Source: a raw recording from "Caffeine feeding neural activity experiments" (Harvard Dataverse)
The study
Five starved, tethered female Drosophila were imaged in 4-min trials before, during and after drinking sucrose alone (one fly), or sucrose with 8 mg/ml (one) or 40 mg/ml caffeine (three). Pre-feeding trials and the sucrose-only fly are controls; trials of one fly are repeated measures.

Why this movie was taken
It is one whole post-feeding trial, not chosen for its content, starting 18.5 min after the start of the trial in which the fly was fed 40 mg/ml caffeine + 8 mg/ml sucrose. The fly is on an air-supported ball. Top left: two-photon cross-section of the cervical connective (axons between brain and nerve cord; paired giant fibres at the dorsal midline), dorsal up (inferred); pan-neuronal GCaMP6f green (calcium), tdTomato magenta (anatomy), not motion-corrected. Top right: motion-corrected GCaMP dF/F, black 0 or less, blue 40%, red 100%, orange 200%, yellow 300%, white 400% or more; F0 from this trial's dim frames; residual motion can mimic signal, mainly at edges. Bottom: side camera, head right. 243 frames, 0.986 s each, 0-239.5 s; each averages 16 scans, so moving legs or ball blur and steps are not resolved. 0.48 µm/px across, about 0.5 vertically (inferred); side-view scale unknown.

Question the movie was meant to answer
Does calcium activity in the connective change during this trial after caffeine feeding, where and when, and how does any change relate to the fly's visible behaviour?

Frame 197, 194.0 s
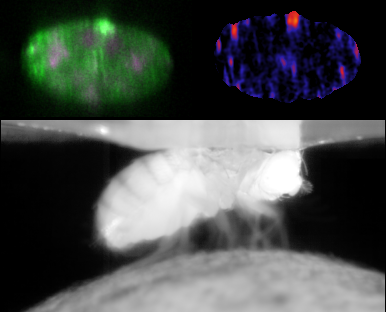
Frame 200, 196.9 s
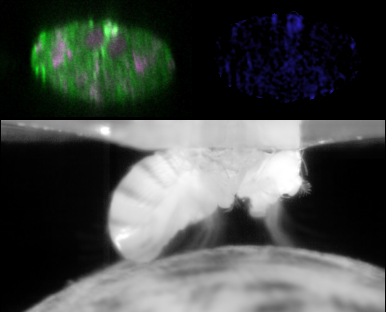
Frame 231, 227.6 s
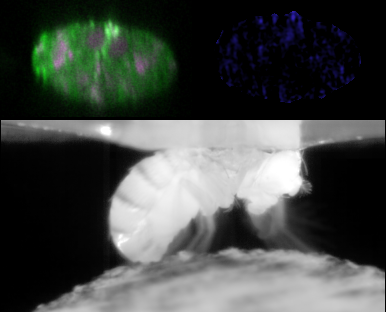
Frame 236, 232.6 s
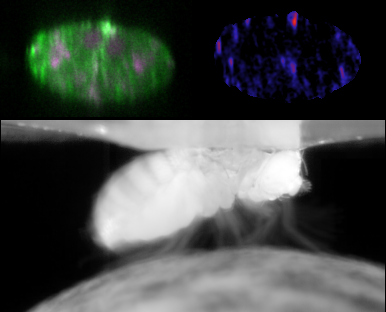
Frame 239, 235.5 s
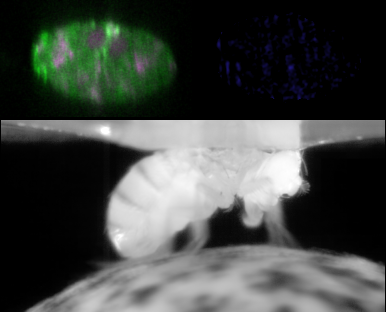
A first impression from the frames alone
Probable proboscis extension appears only in the last third of the trial. Seen: a rounded structure hangs below the head from 171.2 s and recurs (177.2, 187.0-191.0, 197.9, 201.9, 211.8, 225.6, 235.5 s). It is not evident in comparable curled frames such as 34.6, 54.4 or 116.8 s. It occurs both with and without midline activity. Inference: this may be a slow change of state, such as renewed feeding drive, rejection of a bitter meal, regurgitation or rest-related extension. It follows the quiet pause at 158-160 s. The background does not mention it, and caffeine cannot be assigned as cause.

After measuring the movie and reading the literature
Proboscis extends often late in the trial
A caffeine-fed tethered fly, after a few brief earlier extensions, had its mouthpart out in most frames of the last 70 seconds of one recording; two other flies also extended theirs before being fed, although they were standing still and this fly was moving, so the cause cannot be settled.

The test that would decide the cause could not be run: this fly's own trials before feeding, and the sucrose-only fly, were not available. What follows concerns one trial of one fly.

A fly's proboscis is normally folded under the head. In this trial, which began 18.5 min after the start of the feeding trial, a rounded lobe repeatedly drops below the head. Close views show the proboscis, separate from the foreleg in front of it.

The first reader saw a real change but overstated its timing. By eye the proboscis is out in 9 of 172 frames before the late bout, at about 98-102, 107 and 118-120 s. From about 170 s an automatic score finds it out in 58 of 71 frames, against at most 21 of 172 earlier, many of those being legs. The contrast is not made by legs hiding the site: in unobstructed frames it is 36 of 37 against 15 of 104. Each frame averages about one second of 80 fps video, which blurs single extensions and could hide a droplet, but cannot create a lobe that persists over many frames.

Two unfed flies were the available comparison, and both extend. One stands with its proboscis out for most of its trial. The other makes a train and later switches abruptly to sustained extension from frame 227. Extension, even with sudden onset, therefore needs neither meal nor caffeine. The fed trials of the second fly show short trains at 5 min and none at 37 min, where a foreleg partly hides the site.

One measurement counts against simply equating them. The unfed flies extend with an almost still ball (frame change 0.55-0.97), whereas the main fly extends while its ball moves as much as before (about 17.5). This argues against sleep in the main fly, but also means the unfed flies are not matched controls for extension during movement. I lowered my confidence accordingly.

Extended frames have a dimmer connective map, but vigorous movement both brightens the map and hides the proboscis, and too few clear retracted frames remain to separate these.

The passages read of the source paper describe walking-linked fluctuations and late waves; the word search found no proboscis passage. The nearest opened study measured proboscis extension in tethered flies on a ball, described trains, and filtered out long extensions. The behaviour is known. Only a dense bout in a moving, caffeine-fed fly is left, with no evidence for cause. Ordinary spontaneous extension is the best reading, about 70%, inferred.

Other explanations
1. Foreleg or blur artefact: about 1%. Foreleg and proboscis are visible together and the contrast survives in clear-view frames, 36 of 37 against 15 of 104.
2. Effect of the caffeine meal (rejection, regurgitation, malaise, early intoxication): about 12%. For: 18-22 min after a high dose; the paper says high-caffeine flies did not recover; extension here accompanies movement, unlike the unfed movies. Against: 2 of 2 unfed movies show extension; no drop noticed; the same fly-2 dose gave only short trains at 5 min and none seen at 37 min. One trial of one fly.
3. Renewed hunger or sugar-seeking: about 12%, overlapping the best explanation; no taste stimulus is documented, untestable here.
4. Sleep- or rest-related extension: about 3%. Known in resting tethered flies, and possible for the still unfed flies, but ball motion in the main movie is undiminished late (17.5 against 17.8).
5. Connective activity driving extension: about 2%. The overall dF/F association is negative and confounded by legs; the midline difference is weak.

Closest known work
Nearest: PMC10076225 (opened passages). Tethered Drosophila on a ball, proboscis length from a side camera, proboscis-extension trains followed by ascending neurons, said to be seen in deep rest; its event filter removes occasions where the proboscis 'remained extended for long periods of time'. Same: behaviour, preparation, both trains and long extensions. Differs: no caffeine meal; no within-trial onset. Left as new: only that one caffeine-fed, moving fly had a dense late bout, n = 1 trial.
PMC10881036 (opened passages): proboscis extensions in sleep and wake in tethered flies on a ball; differs in overnight brain recording and its focus on sleep.
PMC9411199 (opened passages): source; no proboscis passage found.
PMC5315463, PMC7316511, PMC9292995 (not opened): proboscis motor control and hunger-amplified feeding initiation.

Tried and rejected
Threshold 120 for tip depth: 52-73 early hits, many of them blurred legs. Treating all early hits as extensions: rejected after viewing; by eye 9 remain. Quantitative rate comparison across movies: rejected, pose and baselines differ. Occlusion as the cause of the early-late contrast: tested and rejected. Treating the unfed movies as matched controls: weakened, because their ball is nearly still. Negative dF/F association: not read as biology; too few clear-view retracted frames. Searches on caffeine and proboscis extension, bitter rejection or regurgitation gave no match in the titles returned.

